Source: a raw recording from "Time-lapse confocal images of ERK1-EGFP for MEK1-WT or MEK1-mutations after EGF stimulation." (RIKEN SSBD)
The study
Live human HEK293 cells stably expressing HA-tagged MEK1 (wild type, RASopathy-associated F53S or cancer-derived K57N) and fluorescently tagged ERK1 are treated with EGF. MEK1 phosphorylates ERK; the distribution of ERK1 between cytoplasm and nucleus is the readout of pathway activity. There is one field per genotype, each recorded on a different day, and no unstimulated recording.

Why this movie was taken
It is the F53S recording of the three. Grey is ERK1-EGFP fluorescence, showing where ERK1 lies; HA-MEK1 is not visible. Single panel, one focal plane, 20x/0.75 objective, listed as confocal though metadata suggest widefield. 21 frames, one every 1.5 min, 0 to 30 min by file timestamps. EGF addition is not recorded and is inferred at or near the start; the dose is inferred as 5 ng/mL. Pixel size is uncertain (0.26 or 0.4 µm). Cropped to 1000 x 960 px; one fixed contrast with gamma 0.65, so the brightest pixels clip; no registration or bleach correction. Brightness is not comparable between movies.

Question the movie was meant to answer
In cells expressing MEK1-F53S, how is ERK1 distributed between cytoplasm and nucleus during about 30 min with EGF, and does this change over time?

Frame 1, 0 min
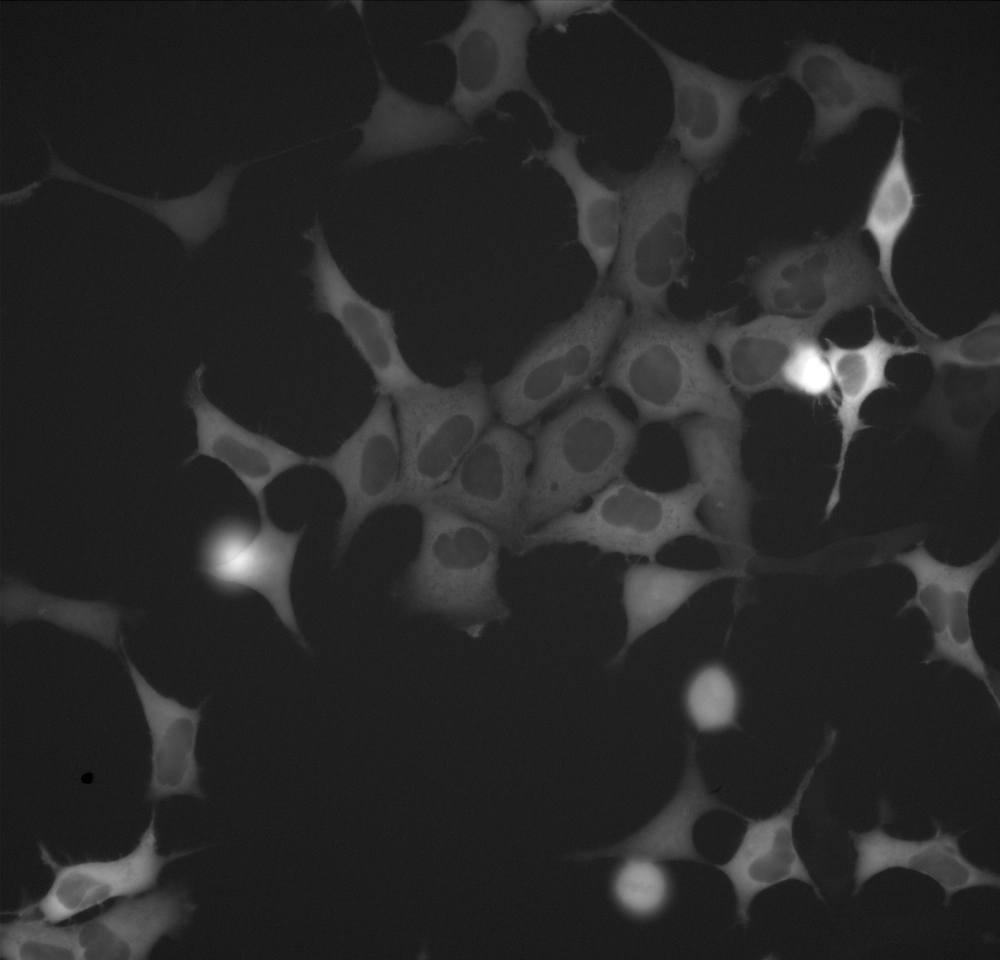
These HEK293 cells report ERK pathway activity by where they hold ERK1-EGFP. EGF binding to its receptor normally activates Ras, then Raf, then MEK1, which phosphorylates ERK1 on a threonine and a tyrosine. Resting ERK is known to dock on MEK1, which carries a nuclear export signal and helps keep it cytoplasmic; phosphorylation loosens that grip, and ERK passes through nuclear pores to reach its nuclear targets. F53S lies next to MEK1's inhibitory helix and is known to raise its basal activity, so the test is whether ERK1 starts out nuclear, and how it moves once EGF acts.

At this point ERK1 is mainly cytoplasmic: in nearly every flat cell with a resolvable nucleus, including the lobed ones, the nucleus is dimmer than the cytoplasm around it. The nuclei are not empty, though some of their signal probably comes from cytoplasm above and below in a widefield image. F53S has therefore not driven ERK1 into the nucleus wholesale, perhaps because the expressed MEK1 also anchors it, although without an unstimulated recording this is not a certain baseline. Cells differ widely in ERK1-EGFP level, and the brightest rounded cells, thick and out of focus, cannot be scored.

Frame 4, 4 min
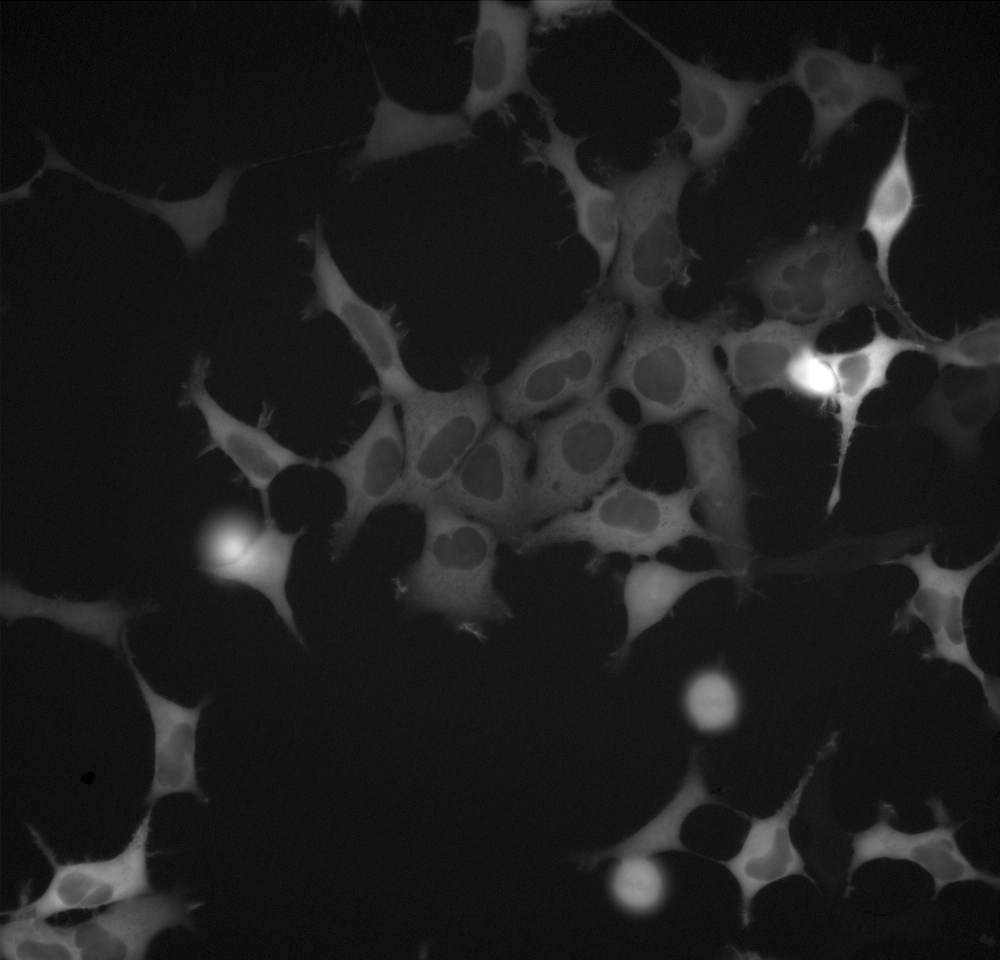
The cells' edges respond before ERK1 visibly moves in most cells. Over these four minutes many cells push out small spiky or ruffled protrusions along free margins and at the tips of their processes. A few are present early on, and they are clearest by now on the slender cells bordering the central cluster and on several cells at the top of the field. ERK1-EGFP makes them visible only because it fills the cytoplasm. In other cells EGF drives such ruffling within minutes through PI3K and Rac acting on actin, so this probably means the receptors are already signalling and supports EGF addition near the start, though neither actin nor the receptor is seen here.

ERK1 itself stays mainly cytoplasmic: nuclei hold at roughly half to three-quarters of the cytoplasmic signal, with no clear filling. The exception is the tapered cell at the cluster's right edge, whose nucleus is only slightly brighter than its cytoplasm at the start and distinctly brighter by 4 min, so its ERK1 is already accumulating there. Elsewhere ERK1 could be phosphorylated but still held by MEK1 or other cytoplasmic anchors, or too little may have entered to see. Empty background also darkens, so the overall dimming is not evidence of ERK1 loss.

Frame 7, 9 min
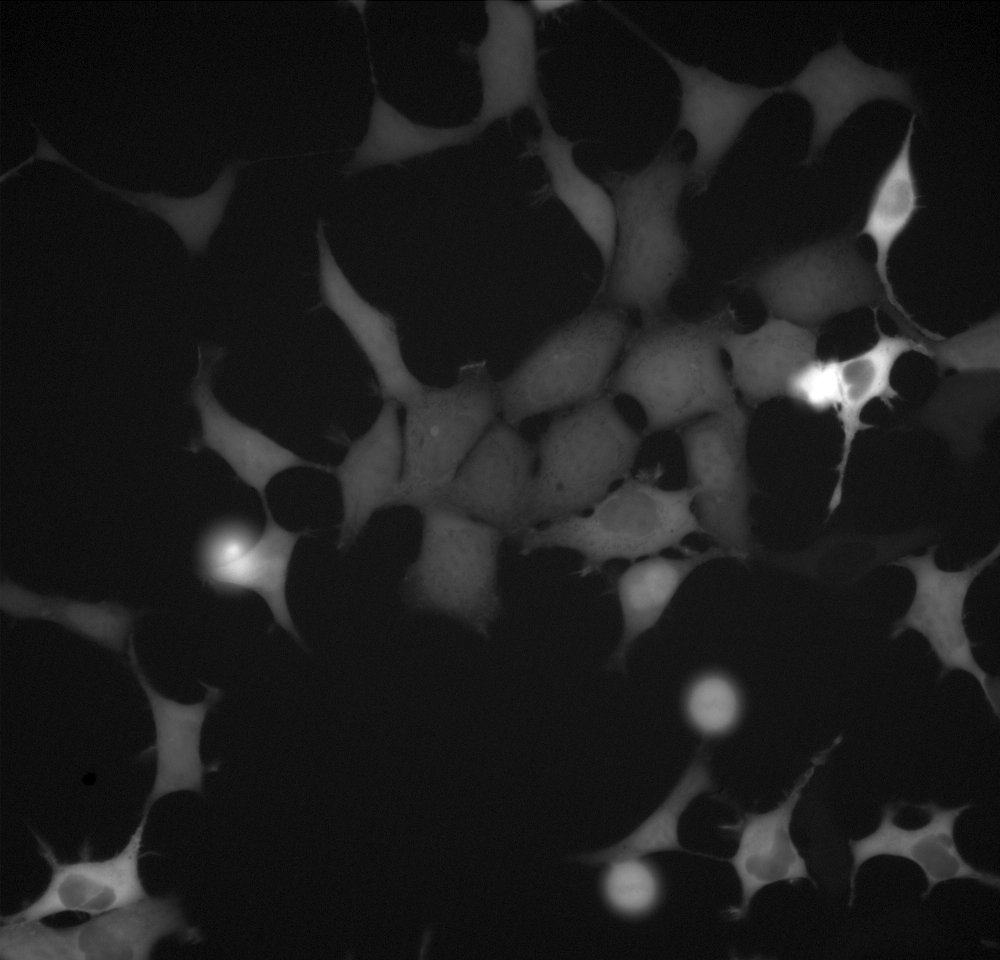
ERK1 now enters the nuclei of most flat cells, so the pathway has switched on across much of the population. Entry is staggered between cells but fast within each, usually taking one or two frames. The cell with the many-lobed nucleus, the slender cells and several cells at the top lose their dark nuclei by about 6 min, and most of the central cluster by 8 min. Nuclei mostly match the cytoplasm rather than outshine it, but in the tapered cell at the cluster's right edge the nucleus becomes clearly brighter at 6 to 8 min and then fades back toward the cytoplasm. Probably MEK1 has phosphorylated enough ERK1 to free it from cytoplasmic anchors, letting it equilibrate through the pores; the tapered cell may also hold ERK1 on nuclear partners for a short time. Defocus is an unlikely cause, since neighbouring laggards keep crisp nuclei.

Several of those laggards are bright, including the triangular and spindle-shaped cells and one at the cluster's lower edge, whose nucleus is only now filling. Excess ERK1 may outrun the available MEK1, though some dimmer cells lag too. Meanwhile, many upper cells have withdrawn their spiky protrusions, so that edge response is transient there.

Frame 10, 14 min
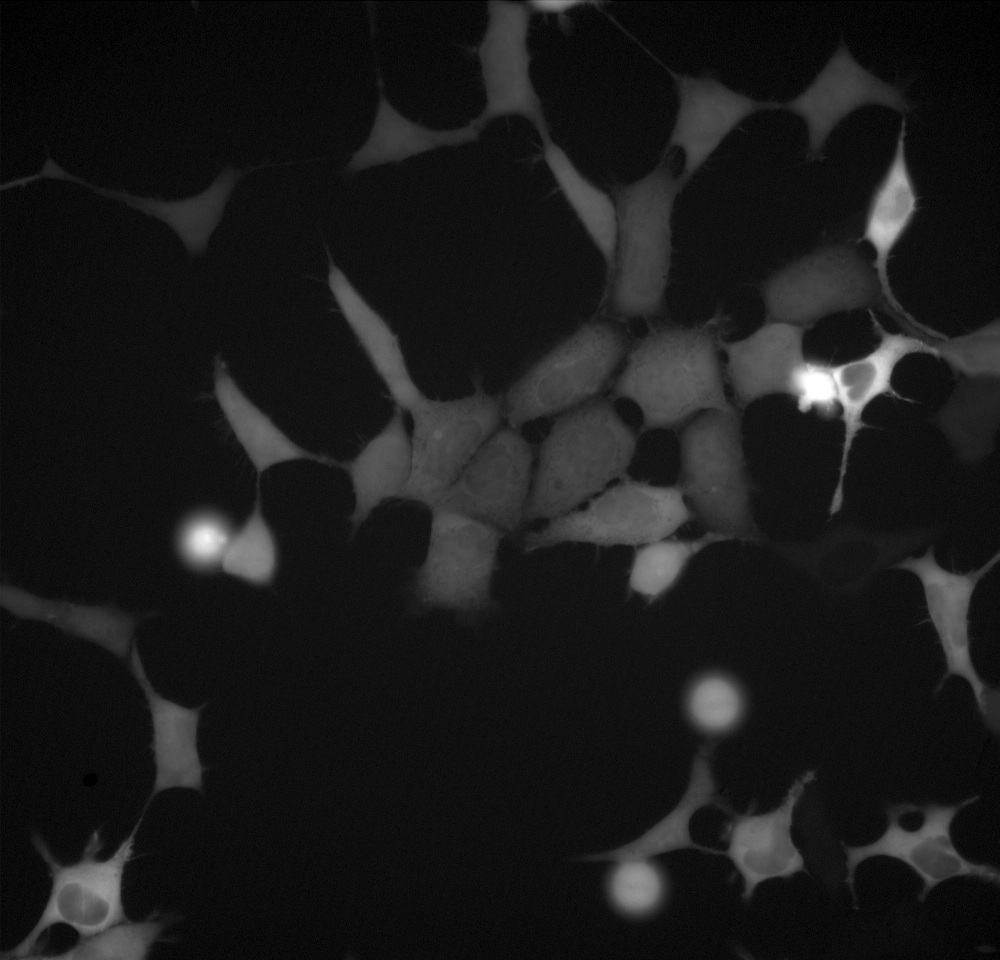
ERK1 entry has levelled off in most cells, while the population now contracts. The bright cell at the cluster's lower edge reaches its fullest nuclear signal at about 10 to 12 min, near that of its thinner cytoplasm. The triangular cell, the spindle-shaped cell and bright cells along the lower part of the field still hold dark nuclei, so their ERK1 remains mainly cytoplasmic; the spindle-shaped cell's nucleus has stayed at about 0.6 of its cytoplasm since the start. In a few central cells, faint nuclear outlines with slightly dimmer interiors reappear by 12 to 14 min. ERK1 may be starting to leave as phosphatases act, but a small focus change could do the same.

Cells also draw in their margins: slender cells shorten and lose their frilled tips, two cells pull in their tails and become pear-shaped, and gaps open around the central cluster. Actomyosin contraction downstream of EGF is a plausible cause, though stress from handling or light is possible. Contraction also thickens cells and can mask nuclear contrast, so full-looking nuclei in the narrowest cells are weaker evidence of entry.

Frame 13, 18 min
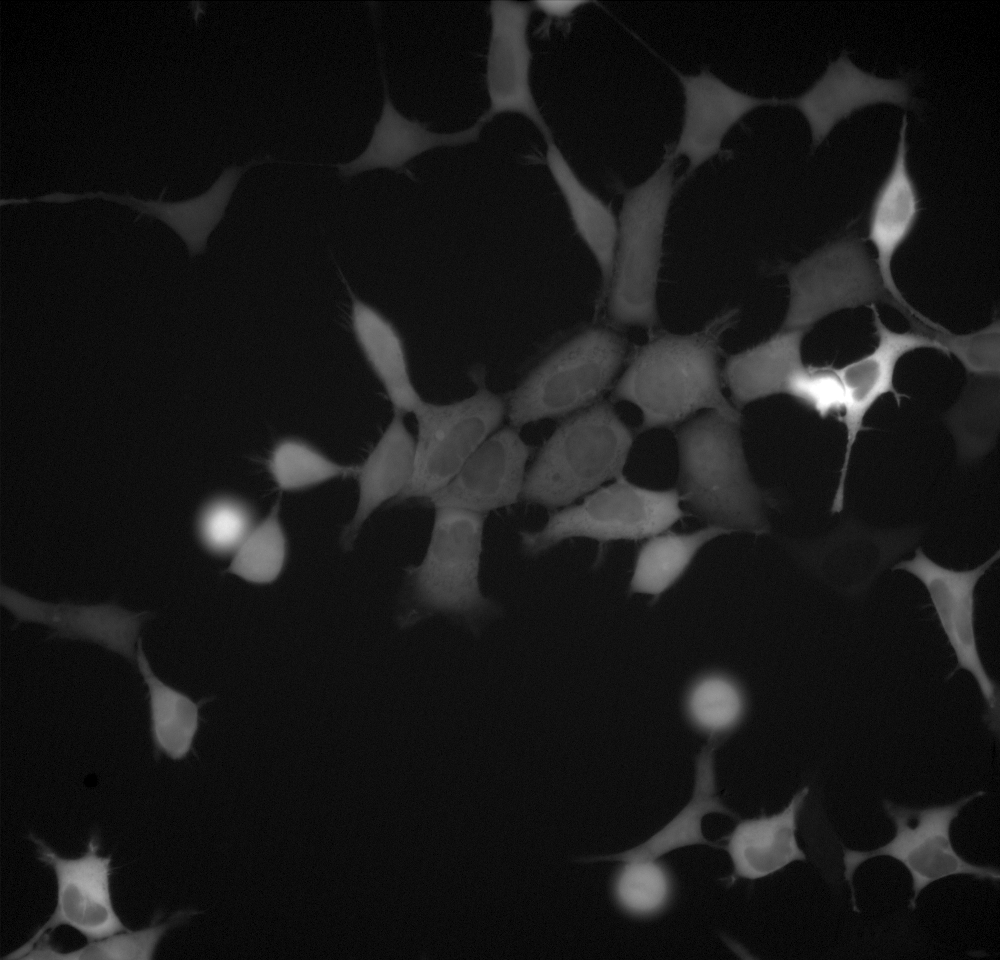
ERK1 is now returning to the cytoplasm in much of the central cluster and in some cells beyond it, so the nuclear response there is transient despite MEK1-F53S. The faint outlines seen earlier become distinctly dimmer nuclei by 16 to 18 min in several adjoining cells, and in the cell below them, the cell at the top edge and the long cell at the right edge. That favours the export reading, although a sharper focus may contribute. Probably phosphatases are outpacing MEK1, and dephosphorylated ERK1 rebinds MEK1, whose export signal returns it to the cytoplasm; receptor downregulation or feedback on Raf could lower the input. The reversal is uneven: one broad cluster cell keeps a nucleus about as bright as its cytoplasm, while the triangular cell's stays dark.

Contraction continues at the periphery. The slender cell left of the cluster collapses into a pear shape mostly by 16 min, leaving fine spikes, probably retraction fibres, and the lower-left cell also rounds. Meanwhile the cell below the cluster extends frilled margins, so edges are not uniformly withdrawing.

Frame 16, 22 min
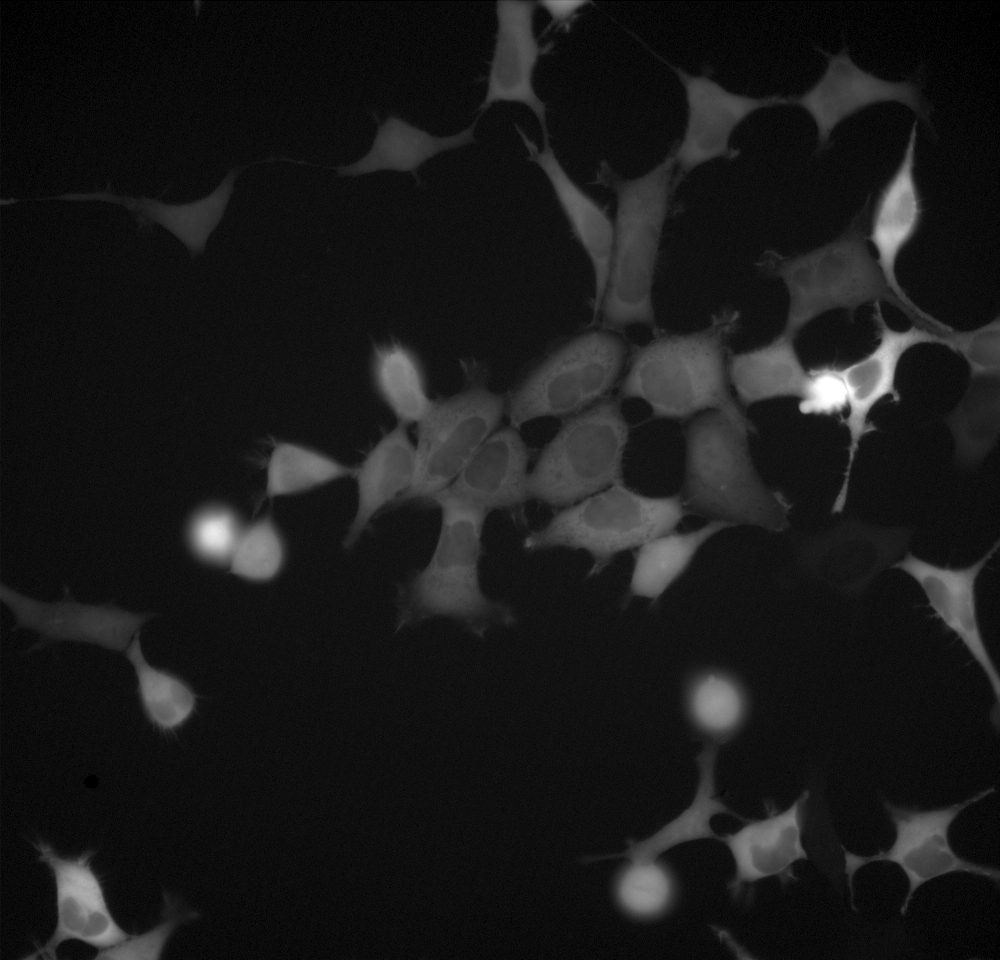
ERK1 export now spreads beyond the first responders, so most flat cells that had filled their nuclei are returning ERK1 to the cytoplasm. The broad cluster cell that was holding out now has a nucleus dimmer than its surroundings, as does the bright cell at the cluster's lower edge. The tall cell above the cluster, the upper cell with the long process and the dim lobed-nucleus cell to the right regain nuclear outlines too. Bleaching would dim both compartments, so it cannot easily explain this change in contrast, though flattening or sharper focus may exaggerate it. F53S therefore does not hold ERK1 in nuclei while EGF is presumably still present; dephosphorylation and re-anchoring probably outpace MEK1.

Shape changes diverge. The slender cell at the cluster's upper left retracts, mostly by 21 min, into a stub with fine spikes. Its pear-shaped neighbour instead broadens its free end, and the cell below the cluster keeps extending frilled margins, suggesting some cells are re-spreading. The thickest cells still cannot be scored reliably.

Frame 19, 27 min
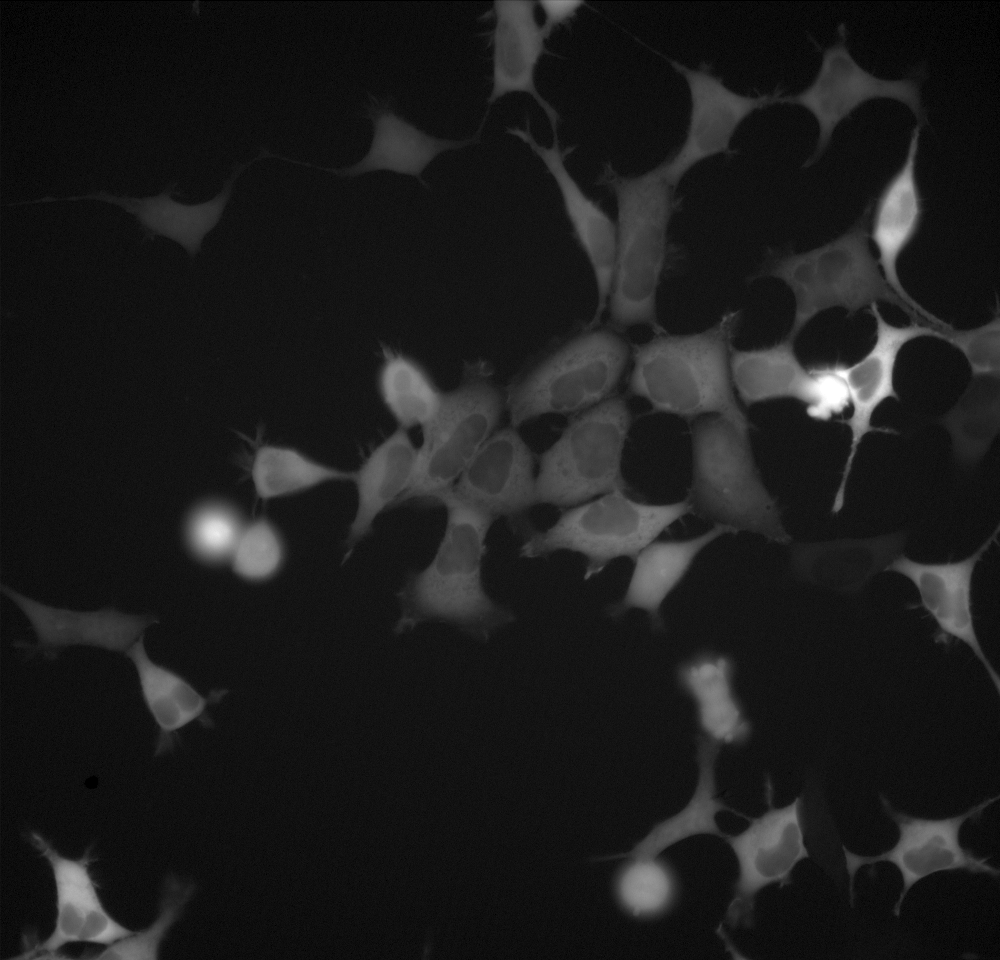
ERK1 stays on its return path to the cytoplasm. Cluster nuclei remain dimmer than their surroundings, and the upper-right star-shaped cell now shows a dim nucleus too. The tapered cell at the cluster's right edge and the bright cell below it still show no dark nucleus, so reversal is incomplete, or thickness hides it.

Meanwhile a rounded cell below the cluster divides. It elongates by 24 to 26 min, blebs at both ends, and by 27 min narrows at its middle. This fits anaphase elongation and early cytokinesis, with a probable actomyosin ring cutting between the daughters while the poles relieve pressure by blebbing. Some rounded cells are therefore mitotic, and with the nuclear envelope broken down the ERK1 readout does not apply to them. EGF is unlikely to have started this division, since mitotic entry takes hours of prior cycling.

The lower-left cell that rounded now flattens and puts out frilled protrusions, and the pear-shaped cell sprouts spikes, supporting re-spreading; flattening also sharpens nuclear contrast.

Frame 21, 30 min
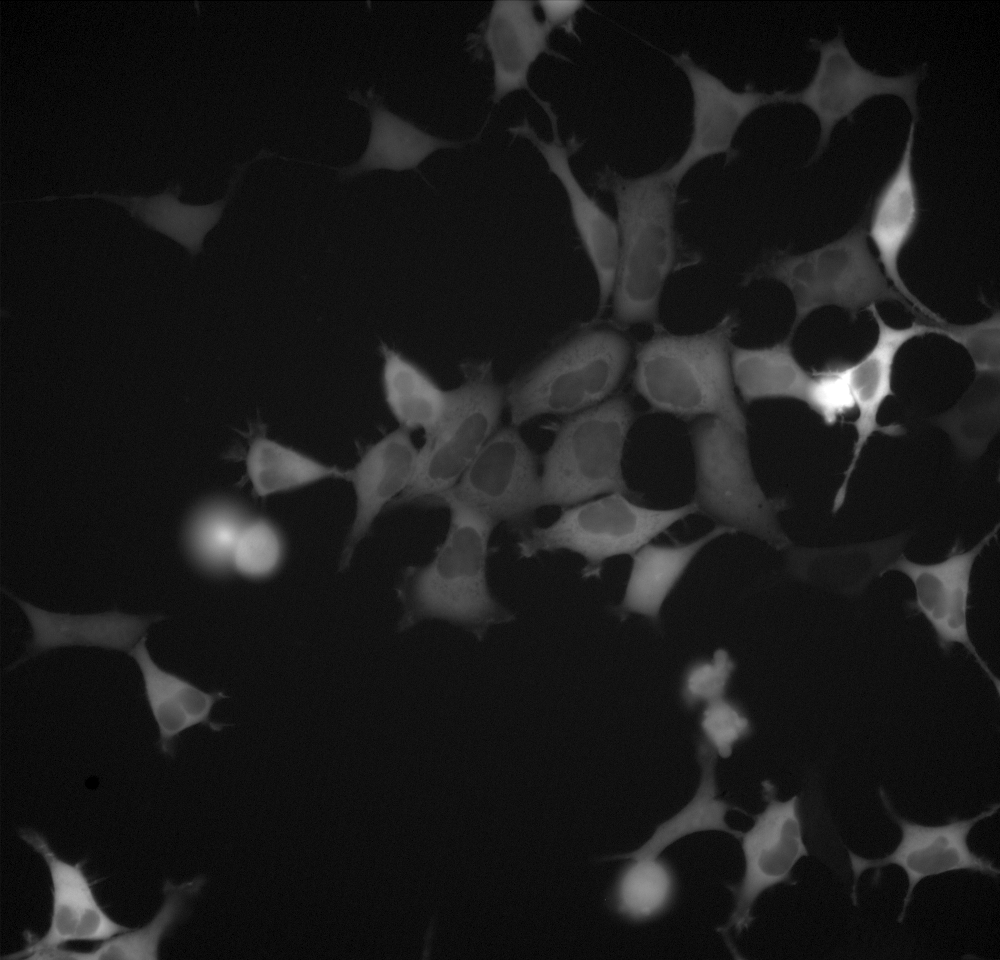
ERK1 ends the recording mainly cytoplasmic again. Cluster nuclei and that of the cell at the top edge stay dimmer than their surroundings, so the 30 minutes trace one pulse: nuclear entry from about 6 to 12 min, then uneven return. F53S permits reversal here, but this field alone cannot show its effect on timing or strength. Location is also not activity: ERK1 could remain phosphorylated in the cytoplasm, and in PDGF-treated fibroblasts ERK activity in both compartments outlasts nuclear accumulation (PMC4023404). The tapered cell and the bright cell below it still lack dark nuclei.

The mitotic cell cleaves rapidly. Its waist pinches deeply by 28 min, leaving two lobed daughters joined, if at all, by a narrow neck at 30 min. Ring constriction probably drives this, while continued blebbing suggests cortical pressure remains high. Final abscission is not resolved, and usually comes much later. Neither daughter yet shows a scorable nucleus. A second rounded cell, further below, turns oval and blebs at 30 min, perhaps entering anaphase too.

Elsewhere, the stubby cell at the cluster's upper left flattens slightly, consistent with gradual re-spreading, and two dim nuclear lobes or nuclei now stand out inside it.

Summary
EGF receptors normally signal through Ras, Raf and MEK1 to phosphorylate ERK1, which loosens its cytoplasmic anchoring and lets it enter nuclei. ERK1-EGFP began mainly cytoplasmic, despite MEK1-F53S. Cell edges became spiky or ruffled by 4 min. ERK1 then filled the nuclei of most flat cells, mainly between about 6 and 8 min and in one bright cell by 10 to 12 min, mostly to parity with the cytoplasm; one tapered cell started earlier and briefly went well beyond parity. Faint dim nuclei returned in central cells from 12 to 14 min, became distinct by 16 to 18 min, spread across most of the cluster by 22 min and persisted to 30 min. Phosphatases and renewed docking on MEK1, which carries an export signal, probably drive the return, but neither is visible. Some bright cells kept ERK1 cytoplasmic throughout. Meanwhile many cells contracted, especially from 9 to 18 min, when the area covered by cells fell by roughly a sixth, and several re-spread after about 22 min. One rounded cell divided from about 24 to 30 min.

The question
In most scorable MEK1-F53S cells, ERK1 distribution changes over time: mainly cytoplasmic at 0 min, near-even between compartments at 9 min, returning to the cytoplasm at 18 and 22 min, and mainly cytoplasmic at 30 min. Timing varies, and bright laggards such as the triangular and spindle-shaped cells barely change. The movie answers the question clearly for this direction and order, but only partly for amount. Widefield haze, cell thickness and possible focus shifts blur the nuclear-to-cytoplasmic ratio, and rounded cells cannot be scored. The movie cannot show that EGF caused the pulse, that F53S altered it, or that ERK1 was inactive after leaving nuclei. In the wild-type recording several nuclei fill at a similar time but dim again sooner, by about 9 to 12 min, while in the K57N recording nuclei are not dark at the start and do not visibly empty; with one field per genotype on different days, these are leads rather than proof.

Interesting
1. Bright cells tend to resist ERK1 entry: the triangular cell, the spindle-shaped cell and several along the lower field keep dark nuclei at 9, 18 and 30 min. Excess ERK1 may outrun MEK1 or receptor input. Confidence is moderate, because some bright cells fill and some dim ones lag. Measuring ERK1-EGFP, HA-MEK1 and phospho-ERK in the same cells would test it.

2. Cells ruffle, contract and partly re-spread over a period overlapping the ERK1 pulse. The shape cycle is clear; its cause is not. Cell-covered area also falls in the wild-type and K57N recordings, so contraction probably does not need F53S. EGF-driven actomyosin changes are plausible, as are handling or light stress. Vehicle controls, with MEK and ROCK inhibitors added separately, would distinguish these.

3. Several nuclei are lobed or possibly double. In the dim cell at the right, the lobes are dark at 0 min, indistinct at 9 min and dark again by 22 min, so they appear to exchange ERK1 together. Lobed nuclei also occur in the wild-type recording, so F53S is not required and ordinary HEK293 variation is the simpler explanation; confidence in shared behaviour is moderate and in its origin low. DNA and lamin staining across genotypes and parental cells, plus photobleaching one lobe, would test this.

